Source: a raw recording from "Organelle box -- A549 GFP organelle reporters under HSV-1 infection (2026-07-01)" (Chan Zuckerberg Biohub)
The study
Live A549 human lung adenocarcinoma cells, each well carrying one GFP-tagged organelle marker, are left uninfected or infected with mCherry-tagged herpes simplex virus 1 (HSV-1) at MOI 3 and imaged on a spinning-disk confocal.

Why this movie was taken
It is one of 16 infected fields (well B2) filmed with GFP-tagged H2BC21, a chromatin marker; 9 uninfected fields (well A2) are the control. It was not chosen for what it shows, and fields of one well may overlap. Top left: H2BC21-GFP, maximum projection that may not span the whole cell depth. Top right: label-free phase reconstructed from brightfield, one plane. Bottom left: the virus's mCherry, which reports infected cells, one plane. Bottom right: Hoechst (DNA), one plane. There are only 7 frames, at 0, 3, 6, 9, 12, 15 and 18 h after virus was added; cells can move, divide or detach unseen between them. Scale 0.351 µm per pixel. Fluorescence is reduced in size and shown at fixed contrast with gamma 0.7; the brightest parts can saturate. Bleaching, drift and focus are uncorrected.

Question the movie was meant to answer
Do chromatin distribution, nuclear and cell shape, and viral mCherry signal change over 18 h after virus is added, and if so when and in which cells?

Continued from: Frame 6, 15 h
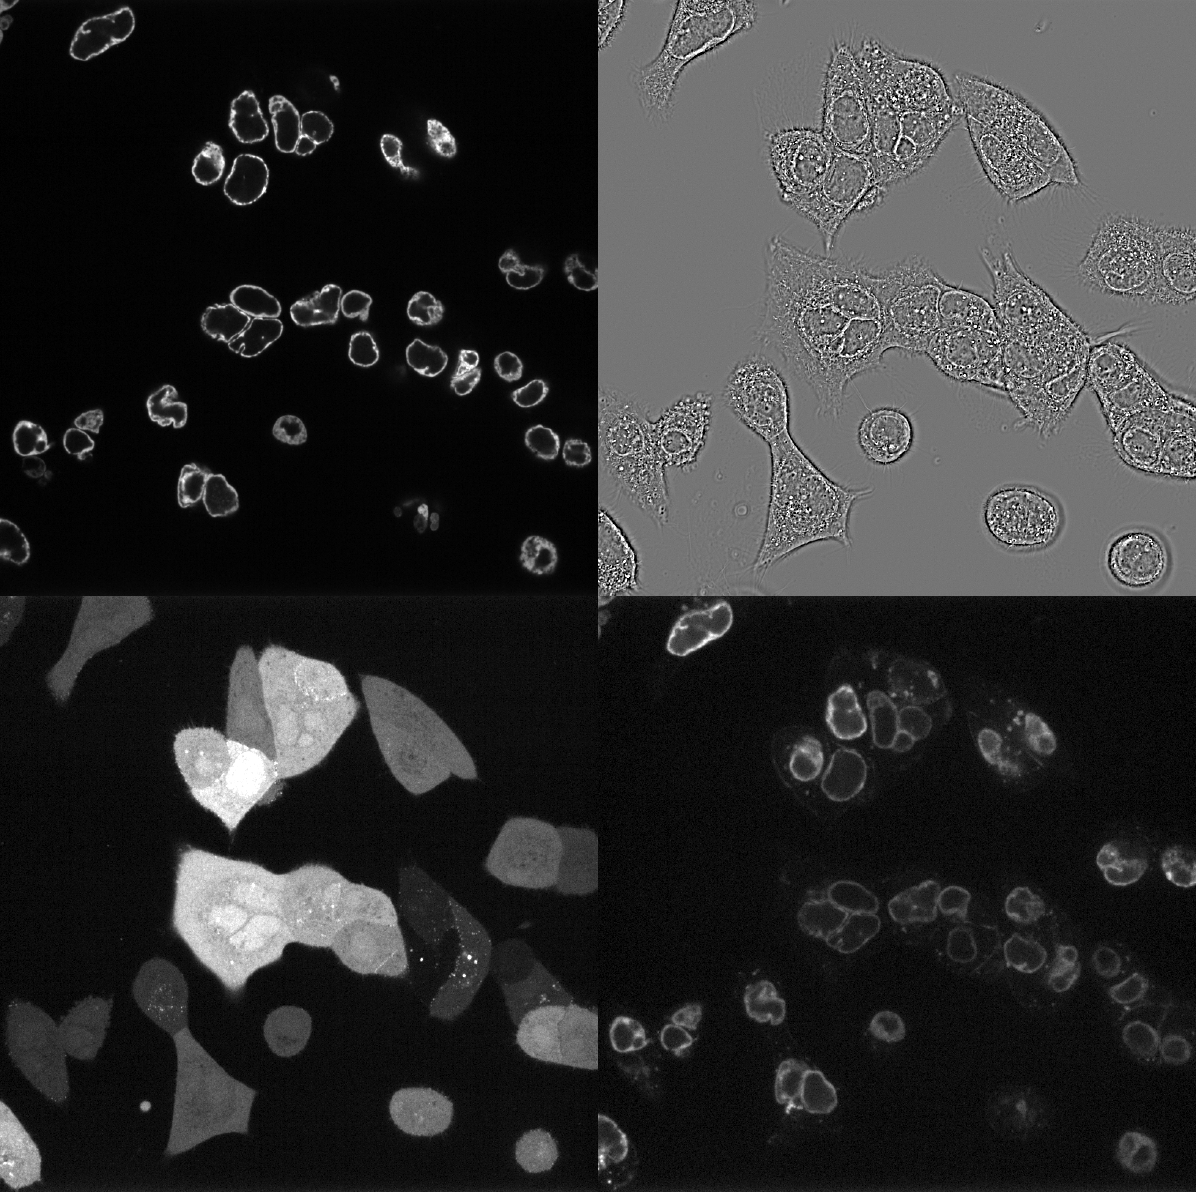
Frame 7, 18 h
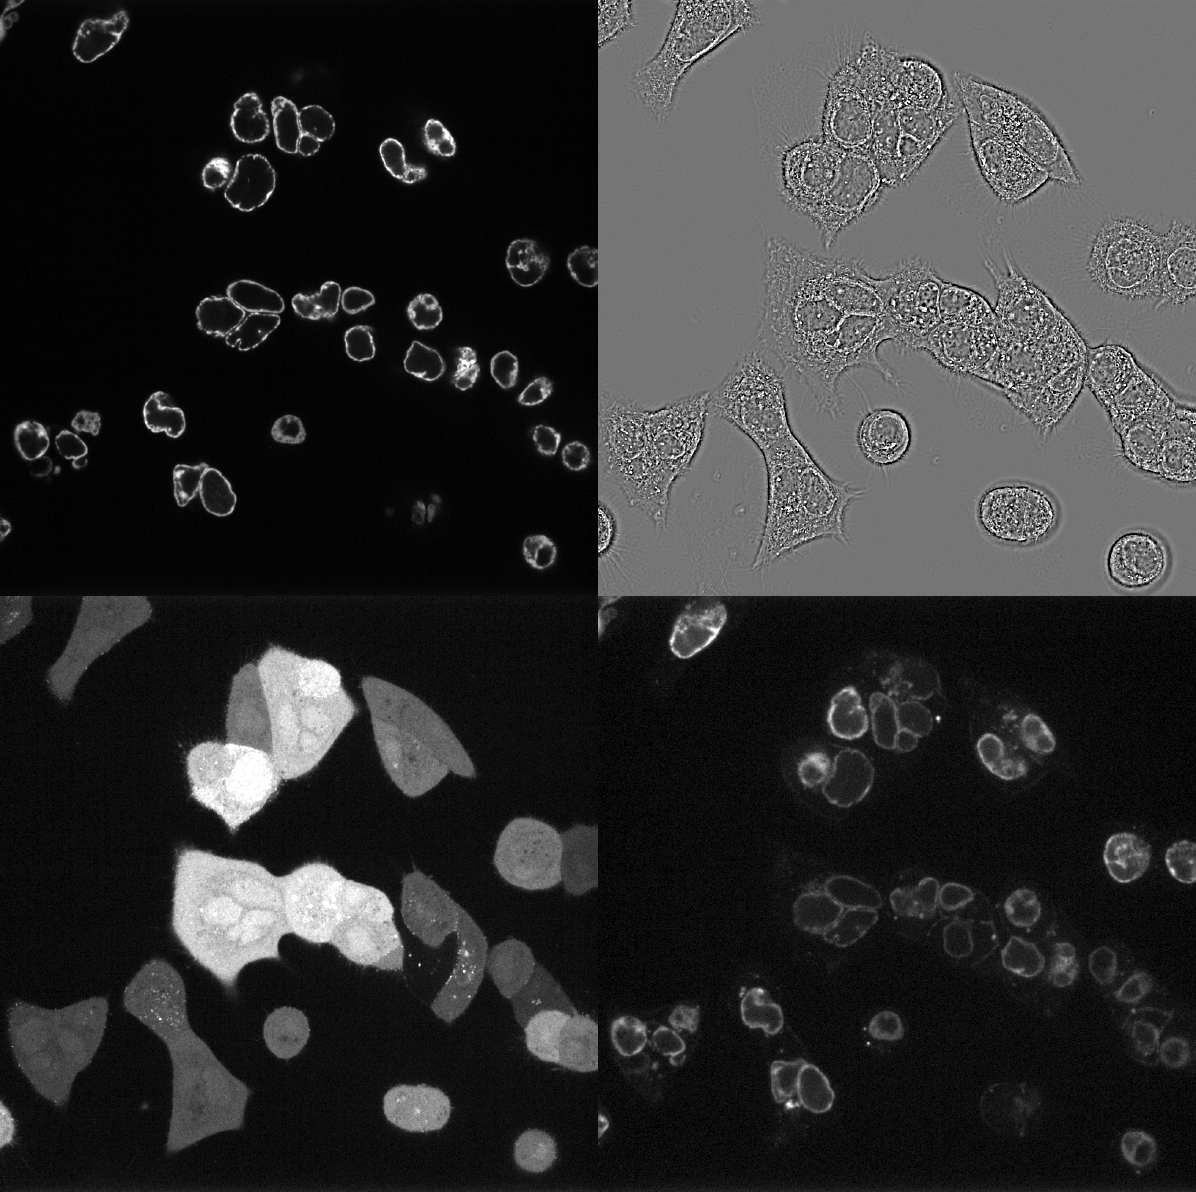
Infection is now in its late phase: the laggards are switching on viral expression, and some neighbouring cells appear to be pooling cytoplasm. In the right island, two cells that were dim now carry clear mCherry. One neighbour with a rimmed nucleus stays only weakly positive and did not brighten after 15 h, with puncta along its borders, so there chromatin displacement has gone to completion on very little reporter.

In the brightest upper cell, the nuclear cavity has enlarged, while the adjoining nucleus has become small and dense, perhaps squeezed by it or condensing independently. Above, a rounded body that was outlined by mCherry puncta has filled with mCherry; its little H2BC21 and faint Hoechst leave its identity uncertain.

The middle group and its upper and lower neighbours are now level in mCherry, which rose only in the dimmer cells: fusion is the simplest reading. The small wedge beside them stays dim and sharply bounded, still without a visible nucleus. The left-edge cells now share one outline without a visible border. They had similar mCherry before the border went, as sister cells would, so its evenness does not itself show fusion; a bridged division that failed to separate is as likely. In the upper elongated pair an mCherry step is now clear, so those cells are probably separate.

Most cells remain attached, so widespread lysis is not evident by 18 h.

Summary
HSV-1 sends its DNA into the nucleus; from other work, viral replication compartments coalesce there and push host chromatin to the periphery (PMC6832731). At 0 h these cells were flat and joined in islands, with mottled H2BC21 and no mCherry. By 3 h they were retracting, many nuclei had small round chromatin holes, and one cell showed faint mCherry. At 6 h a subset expressed mCherry clearly, and several nuclei held large voids low in H2BC21 and Hoechst, probably replication compartments. By 9 h voids in the upper and middle groups had merged inside thin chromatin rims; some of these nuclei swelled while most others shrank in outline. Late starters repeated this sequence from 12 to 15 h while mCherry built up, concentrating in some nuclear cavities. By 18 h nearly every cell was mCherry-positive and most nuclei were rimmed or hollowed. Some neighbours had evened out their mCherry, probably by fusing. One small cell lost its nucleus from view, but most cells stayed attached, so infection remodelled them without widespread lysis.

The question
Largely answered. Chromatin, nuclear shape, cell shape and mCherry all changed in this field. mCherry began in one cell by 3 h and in a subset by 6 h, with large voids; thin rims spread through the upper and middle groups at 9 h, and right-island laggards followed at 12–18 h. Cells covered about 64% of the field at 0 h and 50% by 9 h. Two other infected fields also retracted, whereas three uninfected fields spread and filled in, kept mottled chromatin and steady nuclear size, and never gained mCherry. Retraction, hollowing and probably the 3 h holes therefore go with infection, although only one well of each was compared. In single cells shape is less reliable: one rounded at a presumed metaphase, another while its mCherry was marginal. Three-hour gaps blur onset times, and without a replication-compartment marker the voids' identity is inferred.

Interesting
1. Chromatin displacement can far outrun the reporter. A right-island cell has a fully rimmed nucleus by 12 h, yet at 18 h its mCherry above background is only about 3% of that in the merged middle group. Expression may be late or weak there, so an mCherry threshold may undercount infection. Fairly sure; stain for ICP4 and ICP8 and image more often.

2. Neighbours may fuse early and repeatedly. mCherry around one middle nucleus at 3 h surrounds three at 6 h, two upper-island cells become equal and lose their border by 9 h, and the middle group's neighbours level with it by 18 h. Mutations in four HSV-1 genes can make neighbours fuse (PMC5962101), so this could reflect a syncytial strain, or the cell line. Moderately sure, since expression could converge; test with a membrane marker, mixed dye-labelled cells and sequencing of gB and gK.

3. Divisions may fail to finish. The isolated lower cell, at presumed metaphase at 3 h, has two nuclei at 6 h, a two-lobed outline at 9 h and one rounded outline with even mCherry at 15–18 h. The left-edge cells, bridged by chromatin at 12 h, share one outline at 18 h. Infection may block abscission or re-spreading, or the daughters may have fused. Low confidence, from two cases; image membrane and tubulin every few minutes, with uninfected controls.

